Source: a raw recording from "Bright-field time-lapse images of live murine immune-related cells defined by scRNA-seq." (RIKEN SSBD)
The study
The depositors filmed single live mouse cells, then isolated them with an automated cell picker and profiled them by single-cell RNA sequencing, which gave each cell its type. One set covers three cell lines (T cell, leukemia, hematopoietic progenitor); another covers primary blood CD4+ T, CD8+ T and B cells.

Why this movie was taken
It is one of many recordings in a collection pairing bright-field movies with sequencing-defined cell types, and was not chosen for any event. This cell was assigned to the hematopoietic progenitor line; the three lines were apparently imaged as a mixture (inferred from the file name). Greyscale transmitted light, one focal plane, 20x objective, Nikon Ti2-E; no label, and brightness is optical contrast that depends on focus. 30 frames, 1 min apart, 0 to 29 min. The crop is 32 x 32 µm, enlarged 4x from 100 x 100 px (0.08 µm per pixel as shown), so fine detail is limited. It appears re-centred on the cell in each frame, so travel cannot be measured. Any other cell in view is of unknown type. No treatment is recorded; medium, temperature and substrate are unknown.

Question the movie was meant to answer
What do the shape, outline and internal texture of this cell look like over 29 min, and do they change?

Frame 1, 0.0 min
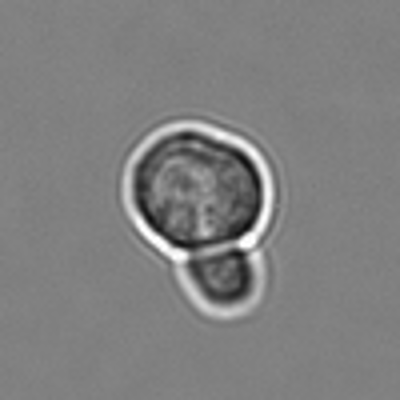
The hematopoietic progenitor is a blood-forming precursor, here a cell line that presumably grows in suspension. Its actin-myosin cortex pulls beneath the membrane against internal pressure, which tends to round the cell. Where cortex weakens or detaches, the membrane can bleb; where actin polymerises, it can push out a protrusion. Cells of this kind typically hold a large nucleus in a thin layer of cytoplasm. The recording asks how stable this shape and interior are over half an hour in an undisturbed cell whose identity comes from sequencing.

At the start, the main body is nearly round, about 10 µm across, with a smooth, continuous edge and one shallow indentation, so the cortex appears to be under tension and the membrane grossly intact. The mottled interior shows a faint curved boundary that may be the nuclear edge, and a few dark granules, probably organelles or lipid droplets; without a label neither can be assigned.

A smaller body, roughly 5 µm wide, sits against one side, separated by a thin, nearly straight interface. That interface could be the contact with a small adherent cell or cell fragment, or cortex lying across the constricted neck of a bleb or protrusion; an unequal division is not excluded. Whether the small body changes shape, retracts or detaches should help decide.

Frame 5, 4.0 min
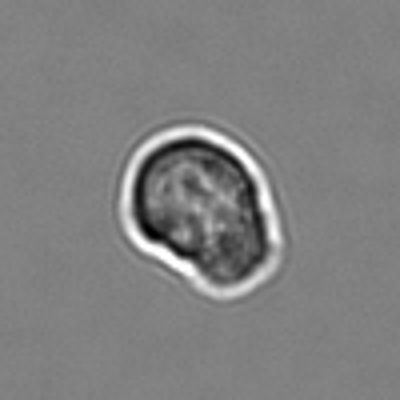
The progenitor is repeatedly remodelling one pole of its surface, and the smaller body looks like part of this cell. Within a minute that body becomes two-lobed and its straight boundary breaks up. It is then pointed at 2 min and rounded behind a curved boundary at 3 min. By 4 min the boundary is gone and granular cytoplasm appears to run from the main body into a broad, blunt lobe, making the cell pear-shaped. A small cell sliding over this one is not fully excluded.

Blebbing probably explains it. In other cells, pressure drives membrane off the cortex within tens of seconds (about 20 s in T cells made to bleb, PMC7028084), and a new cortex forms under the membrane while the old one is broken down (PMC12699424); an old layer not yet removed could be the boundary that comes and goes here. One-minute sampling cannot separate one reshaping bleb from several in succession. The rest of the outline stays smooth and rounded, so the weak or protrusive cortex seems confined to this pole, suggesting polarity rather than blebbing all over.

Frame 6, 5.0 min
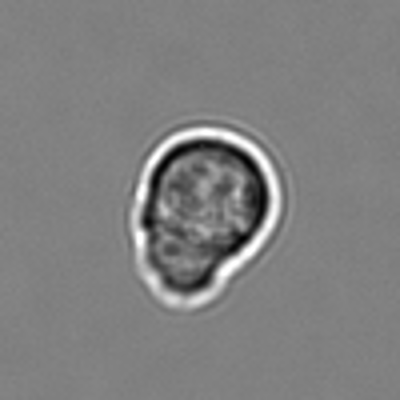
The progenitor keeps its protrusive pole but reshapes it again: the broad, blunt lobe of a minute ago is now stepped, with a wide shoulder next to the main body and a narrower rounded tip about 4 to 5 µm across. A new bulge pushed out from an older one would give this profile, as would a contracting ring of cortex narrowing the lobe's end; one frame cannot decide.

A faint, uneven dark band again crosses the lobe's base between two notches in the outline. Cortex rebuilding or contracting there is a plausible cause, though a fold or focus shift could look similar. A dark granule lies beyond the band, which supports the lobe holding cytoplasm rather than only clear fluid.

The lobe also points in a different direction, by roughly 50°, and the coarse pattern inside the main body turns by a similar angle, about 60°, in the same sense. The whole cell therefore probably turned. A weak cortical site moving around the edge, as travelling blebs do in some other unattached cells, would not carry the interior with it and fits less well. The main body is rounder again, so cortical tension there appears intact.

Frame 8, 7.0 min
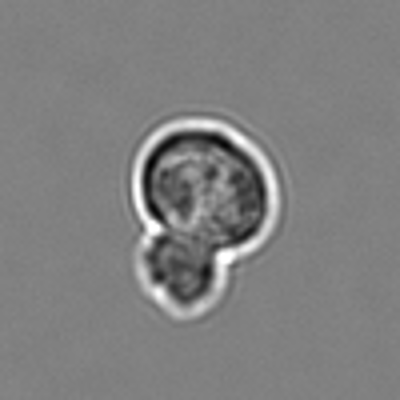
The progenitor narrows the junction between its main body and the lobe, probably because cortex contracts around the base. At 6 min the lobe is a blunt taper with a broad base. A minute later, sharp notches on both sides mark a neck roughly 5 µm wide, with a lobe close to 6 µm across beyond it. Pressure swelling the lobe past a stiffer ring of cortex could give the same shape.

Mottled cytoplasm appears continuous through the neck, with no clear boundary across it, so the lobe still seems open to the cell. The loss and return of the notches argues against steadily progressing division.

The lobe is now lumpy, with dark granules near its edge, and keeps roughly its 5 min direction. Simple blebs in other cells usually come and go within a minute or two (in T cells made to bleb, about 20 s to grow and 30 s to retract, PMC7028084), so blebbing alone now explains this pole less well; a persistent, organelle-containing protrusion, perhaps like the uropod of motile blood cells, is plausible. Without measurable travel, I cannot call it front or rear.

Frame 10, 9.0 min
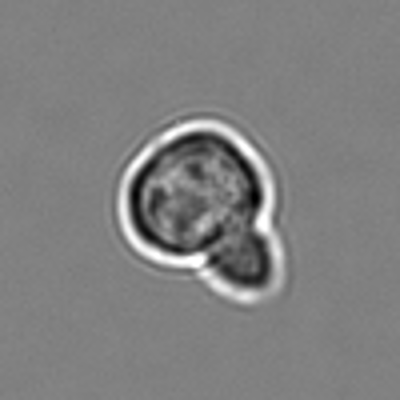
The progenitor keeps its lobe without pinching it off: a boundary forms across the neck and then breaks up, while the neck's outer width hardly changes. At 8 min a nearly straight, pale band separates the main body from a squarer, granular lobe, much as at the start. By 9 min mottled cytoplasm again seems to run through part of the junction, with a dark edge remaining along one side. A partial cortical ring that assembles and disassembles could do this, though tilt or focus could also hide and reveal the opening. This recurrence further weakens the case for steady division.

The lobe also becomes smoother and somewhat smaller, probably as cortex tightens or some contents flow back. It swings by roughly 45°, mostly in the last minute. Coarse dark and pale patches inside the main body shift in the same sense, so the whole cell probably turned, rather than the weak cortical site travelling around it; patches this indistinct cannot be tracked securely.

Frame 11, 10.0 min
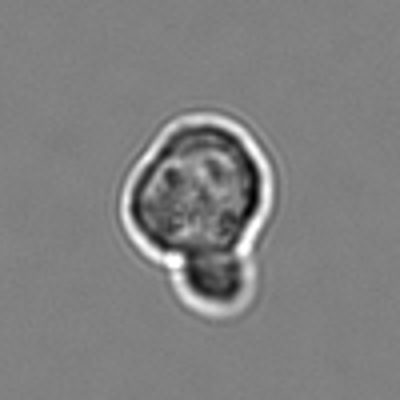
The progenitor now deforms at both ends: as the boundary re-forms across its lobe's base, the opposite side of the main body rises into a broad, shallow cap beside a flattened flank. A thin crescent of cytoplasm lies beneath the cap, inside a curved boundary that was fainter a minute ago. The cap may be a shallow bleb or protrusion lifting from older cortex, or cytoplasm gathering over the nucleus, whose edge that boundary could be. Cortical remodelling therefore looks less confined to one pole than it did at 4 min.

The lobe becomes a short, blunt stub about as wide as its neck, roughly 4 to 5 µm. Contraction of the lobe could have driven contents back and helped raise the cap, but one focal plane cannot show that volume moved.

The lobe swings back by about 25°, undoing half of its last swing. Coarse internal patches may shift back with it, which would fit the whole cell rocking rather than turning steadily one way.

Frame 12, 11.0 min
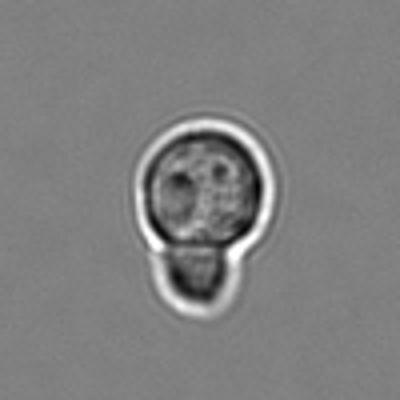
The progenitor draws its main body back to a nearly perfect circle, probably as the cortex re-forms and contracts beneath the cap. Within a minute the cap, its crescent and the flattened flank are gone, which suits a short-lived shallow bleb better than cytoplasm resting over a stable nuclear edge, though refocusing could hide such an edge.

The body also looks about 7% narrower, while the lobe becomes slightly longer and tapers toward its tip. The lobe gains far less outlined area than the body loses, so the body probably became rounder and taller, with at most a little cytoplasm squeezed into the lobe. The boundary across the neck is now straight and continuous, its clearest form since the start, so a cortical ring or sheet there may have tightened with the rest.

Two dark spots, possibly nucleoli or granules, barely turn while the lobe swings a further 15° back. Local reshaping at the neck therefore explains this small swing better than whole-cell turning. A smooth oval area, about 3 by 4 µm, lies below one spot. A similar oval lay in much the same place at 7 to 8 min, so the interior has regained its earlier arrangement as the lobe returned to its earlier direction; the oval's identity is unclear.

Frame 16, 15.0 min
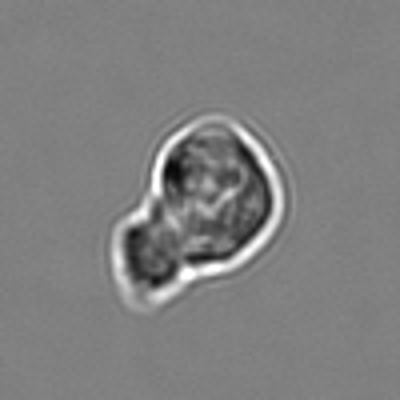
The progenitor holds a rounded, presumably tense main body until 14 min, then deforms abruptly within the next minute. During the quiet phase the lobe keeps reshaping, bulging sideways at 13 min and becoming pointed by 14 min. The boundary across the neck breaks partly and re-forms. A dark internal spot and the oval region turn together by about 20° at 13 min, roughly twice the lobe's swing, so the contents are not locked to the lobe. The cortex thus seems stable around the body but still active at this pole.

By 15 min the body is angular, and a shallow cap rises on its far side, about 40° away from the point directly opposite the lobe, so it need not be the same cortical site as the cap at 10 min. A renewed imbalance between cortical contraction and internal pressure could explain this. Granular cytoplasm again appears continuous through the neck, whose width changes little, further against steady division.

The lobe swings about 40°, and dark patches appear to shift in the same sense, so the cell probably turned. The oval region, visible again at 12 and 13 min, becomes patchy, then unrecognizable; turning or focus could hide it, and its identity remains open.

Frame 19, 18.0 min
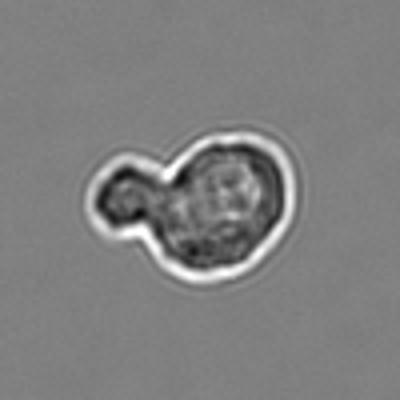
The progenitor goes through another cycle of rounding up and reopening, with its body shape and neck changing together. By 16 min the cap has receded and the body is rounder. At 17 min it is nearly circular, and a thin, straight boundary closes off an oval lobe. A minute later the boundary is gone and granular cytoplasm appears continuous through the neck. Closure again coincides with a round body, as at 11 min, so cortical contraction may affect both, although the capped cell at 10 min shows the link is not strict.

On reopening, the lobe shrinks only slightly, to about 4 to 5 µm, while the body widens by roughly a tenth and bulges toward the neck. The lobe loses about 1 µm² of outlined area and the body gains about 8 µm², so flow out of the lobe cannot explain the widening; the body probably flattened or tilted as its cortex relaxed. The return to an open neck further weakens the case for division.

The lobe swings roughly 45°, all in the last minute. Internal patches match across it only weakly, though best at a similar turn, so whole-cell turning is likely but unconfirmed. A rounded, paler region away from the lobe may be nucleus.

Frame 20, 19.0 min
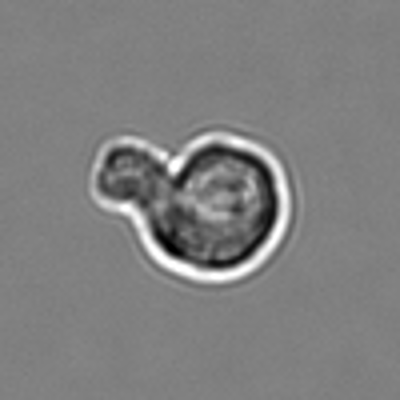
The progenitor tightens back toward a round body, but this time its neck stays open. The angular flank opposite the lobe smooths and the body narrows slightly, as expected if cortical tension evens out, although the thicker dark rim suggests the cell also became taller or shifted in focus. Granular cytoplasm still appears continuous through a neck about 4 µm wide, with only a short dark edge entering from one notch. Rounding and closure are therefore linked more loosely than they seemed at 18 min.

The lobe hardly changes length, becomes slightly narrower and swings about 15° further. One notch stays nearly fixed and sharpens while the opposite one shifts along the body, which suggests bending at the neck through uneven cortical contraction. The coarse internal pattern fits a turn of about the same size, so modest whole-cell turning is at least as likely.

The paler region stays away from the lobe and is clearer, roughly 5 to 6 µm across with dark spots inside. That persistence strengthens the case for a nucleus, and the spots could be nucleoli, but without a label neither is confirmed.

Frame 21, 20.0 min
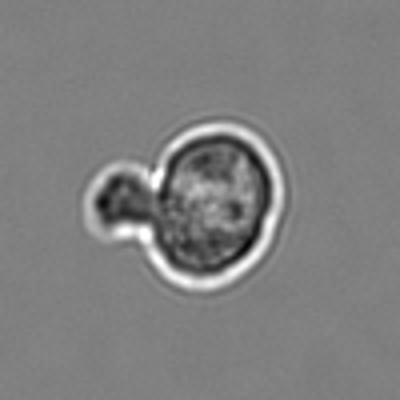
The progenitor draws its lobe in and tightens the neck while its main body becomes oval. The lobe shortens to roughly 4 to 4.5 µm, the neck narrows to about 3 µm, and the body lengthens across the lobe's axis to about 11 by 9 µm. Cortical contraction around the lobe and its base probably pushes some cytoplasm back into the body, but the lobe's weaker outer rim suggests that tilt or focus also contributes.

A dark edge now spans part of the neck and continues faintly toward the other notch, so the boundary is partly rebuilding. It does so as the body becomes less round, further weakening the link between rounding and closure. A shallow dent opposite the lobe points to uneven cortical tension there too.

The lobe swings back by almost 20°, reversing its last move, while one dark internal spot barely moves. That favours bending at the neck, though so small a turn is hard to exclude. Fine granules, probably organelles, lie between the neck and the paler possible nucleus, whose edge is less distinct.

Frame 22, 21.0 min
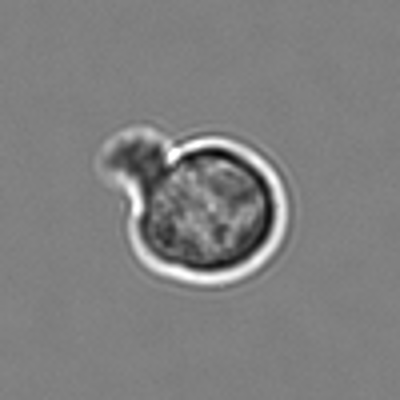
The progenitor probably turns as a whole while its cortex restores a rounder body. The lobe swings roughly 35°, and three internal dark patches, including the spot that stayed nearly still a minute ago, shift by a similar angle in the same sense. That match is the best support so far for turning, unlike the previous minute, when bending at the neck fitted better. The one-minute gap still leaves some doubt about matching them.

The body changes from about 11 by 9 µm to roughly 10 by 9.5 µm, consistent with tension evening out. The dent opposite the lobe has gone and a shallow one lies elsewhere, too far round to have been carried there by the turn, so weak spots in the cortex probably come and go.

A diffuse dark band now spans most of the neck, suggesting further rebuilding of the boundary. The lobe's rim is blurred, so the lobe probably tilts out of focus, and its size and openness are uncertain. The possible nucleus also loses its clear edge.

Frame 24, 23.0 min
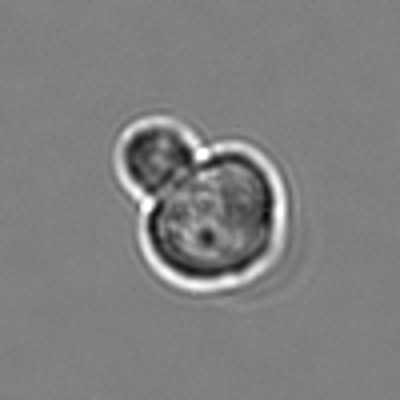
The progenitor brings its lobe back into the focal plane and partly walls it off again. By 22 min the lobe's rim is sharp, supporting tilt at 21 min and making real shortening at 20 min less certain. By 23 min the lobe is nearly round, about 5.5 µm across, and its neck is wider, so tightening has not continued. One notch almost smooths away at 22 min, then sharpens, while two short, parallel dark edges with a pale strip between them cross much of the neck. Opposed cortical layers could produce this, but the lobe's openness stays uncertain.

Opposite the lobe, the body flattens and a new faint arc lies 1 to 2 µm beyond its edge. A thin protrusion or shallow bleb out of focus is plausible, as caps formed opposite the lobe before; an optical fringe is possible.

The lobe swings only 10 to 15°, while a dark internal spot, perhaps a nucleolus or granule, shifts further in the same sense, so contents may move partly independently.

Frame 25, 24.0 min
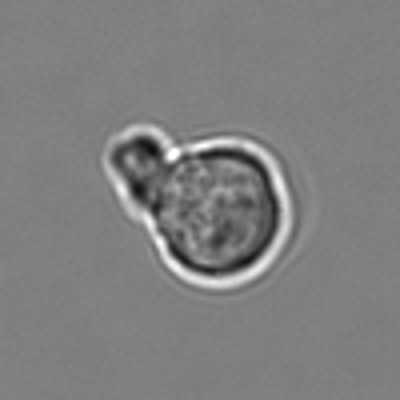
The progenitor's lobe narrows and becomes lumpy while its main body rounds up again. The lobe changes from a smooth circle about 5.5 µm across to an irregular stub roughly 4 to 4.5 µm wide, but its tip stays at least as far from the body, so it is squeezed rather than drawn in. The flattened flank opposite it becomes curved. Cortical contraction around the lobe could do this and return a little cytoplasm to the body, although tilt could also make the lobe look narrower, and the body does not widen measurably.

The paired edges across the neck have broken up, leaving dark patches on one side. Granular cytoplasm now reaches the junction, so the lobe may be open again, further evidence against steady division. The faint arc opposite the lobe is weaker and lies farther round the body, which suits a receding bleb or thin protrusion, or a changing optical fringe.

The lobe swings back by nearly 20°, but its notches move unequally: one stays sharp and shifts more, while the other becomes shallow. The dark internal spot, now blurred, barely turns, so uneven contraction at the neck explains the swing better than whole-cell turning.

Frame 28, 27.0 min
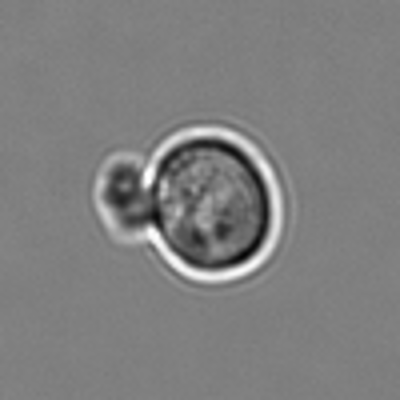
The progenitor closes off its lobe, partly reopens and closes again within three minutes, while its main body deforms and then rounds up. At 25 min a curved pale boundary continues the body's outline across the neck, although the body is oval, about 11 by 9.5 µm; closure therefore does not require a round body. By 26 min the body is angular, with a flat side and shoulder beside one notch, and only a short dark edge crosses part of the neck. At 27 min the body is smooth again and its dark rim runs across the neck, as if cortex had rebuilt and tightened there, though tilt or a taller body could also produce this. Such walls keep a small attached cell or fragment possible.

The lobe's blurred rim at 27 min suggests tilt, so its apparent shrinkage is uncertain. It first swings slightly one way, then about 35° the other way. To 26 min the internal pattern turns about as far as the lobe, but by 27 min it does not follow, so modest whole-cell turning gives way to bending at the neck. Two dark spots, possibly nucleoli or granules, are consistent with this, shifting less than the lobe overall.

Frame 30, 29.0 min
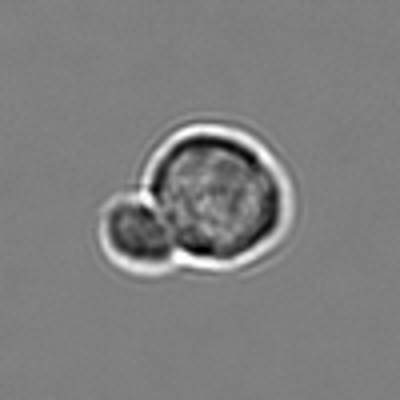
The progenitor ends the recording by rounding up and then deforming again, while its lobe stays attached. At 28 min the body is nearly circular, a little under 10 µm across, and a dark edge closes the neck behind a lobe flattened into a dome. By 29 min the body is angular and slightly wider. On the side away from the lobe its dark rim is interrupted, and a shallow shoulder bulges beside the gap; caps also rose on the far side at 10 and 15 min, though not at one fixed angle to the lobe. Cortex probably weakened or detached locally at that site.

The lobe becomes a granular oval, about 5 µm across. A patchy pale band replaces the dark edge at the neck, so its openness remains uncertain. The lobe swings about 30° over two minutes. A diffuse dark patch may shift in the same sense by 28 min but cannot be followed to 29 min.

Over 29 min the cell repeatedly reshapes without separating, which argues against steady division. A persistent protrusion fits best, but a small attached cell or fragment cannot be excluded.

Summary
This blood-forming progenitor keeps a rounded main body, probably because a contractile cortex resists internal pressure, while one pole stays deformable. A smaller granular lobe is attached throughout. It begins behind a straight boundary (0 min), merges into a pear shape (4 min), then narrows at a neck about 5 µm wide (7 min). The boundary repeatedly appears and breaks up: it is clearest at 0, 11, 14, 17 and 28 min, while granular cytoplasm seems continuous through the neck at 9, 15 and 18 min. Cortical layers assembling and disassembling could explain this, as could tilt or focus. The body alternates between nearly circular (11, 17, 28 min) and angular or oval (15, 20, 25, 29 min), with caps or shoulders on the side away from the lobe at 10, 15 and 29 min that suggest local cortical weakening. Rounding and neck closure often coincide, but not always. The lobe's direction rocks back and forth, changing by about 170° between 9 and 23 min and then swinging back by about 70° by 29 min. The internal pattern usually turns with the large swings (clearest at 5 and 21 min), so the whole cell probably turns, with some bending at the neck (11, 27 min). The cell neither separates nor shows steady division.

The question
The movie answers this partly. Shape and outline clearly change: a smooth, rounded body about 9.5 to 11.5 µm across carries a lobe of roughly 4 to 6 µm, and both reshape within minutes without a lasting trend (0, 4, 11, 18, 29 min). The outlined area of the whole cell varies by only about a tenth, and tends to be smaller when the body is round. The outer edge stays continuous, so the cell appears grossly intact. The interior stays mottled and granular, but its patches shift as the cell turns or focus changes; an oval region and a dark spot seen at 7 to 8 min are back in much the same places at 11 to 13 min. A paler region with dark spots (18 to 19 min) is a possible nucleus, unconfirmed. Tilt (21, 27 min) limits size measurements. Three other recordings of this line show an almost round cell, a cell with changing corners, and a cell with irregular protrusions that come and go within minutes, but no comparable lasting lobe. Whether the lobe belongs to this cell remains probable rather than proven.

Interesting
1. The lobe outlasts simple blebs, which in T cells made to bleb grow and retract within about a minute (PMC7028084). It may be a uropod-like pole, as primitive blood cells form when they migrate (PMC2794375); an attached cell or fragment remains possible. In a T-cell recording from the same dataset, two touching cells keep a bright, sharp wall between them in all 30 frames, whereas this boundary is weaker and often lost in the cell's own texture, which favours one cell. Confidence is moderate. Membrane dye, a nuclear label, uropod markers such as ezrin or CD44, and bleaching a cytoplasmic fluorophore in the lobe would test polarity and continuity.

2. The neck boundary comes and goes while the lobe stays attached. It could be a reversible cortical ring or sheet. Confidence is low to moderate, because focus can mimic it. Fast three-dimensional imaging of actin and myosin II, with and without blebbistatin, would show whether a ring forms.

3. Caps recur on the side away from the lobe, and rounding often accompanies neck closure. Cortical tension may couple the two ends. Flow between lobe and body is not a sufficient explanation: the body's outline shrinks by about 7 µm² at 11 min and grows by about 8 µm² at 18 min while the lobe changes by only about 1 µm², so the body probably becomes taller or flatter. Confidence is low: one plane cannot measure volume, the caps are not at one fixed angle to the lobe, and closure also occurs in an oval body (25 min). Volumetric imaging with a myosin reporter, followed by local cortical ablation at one end, would test coupling.

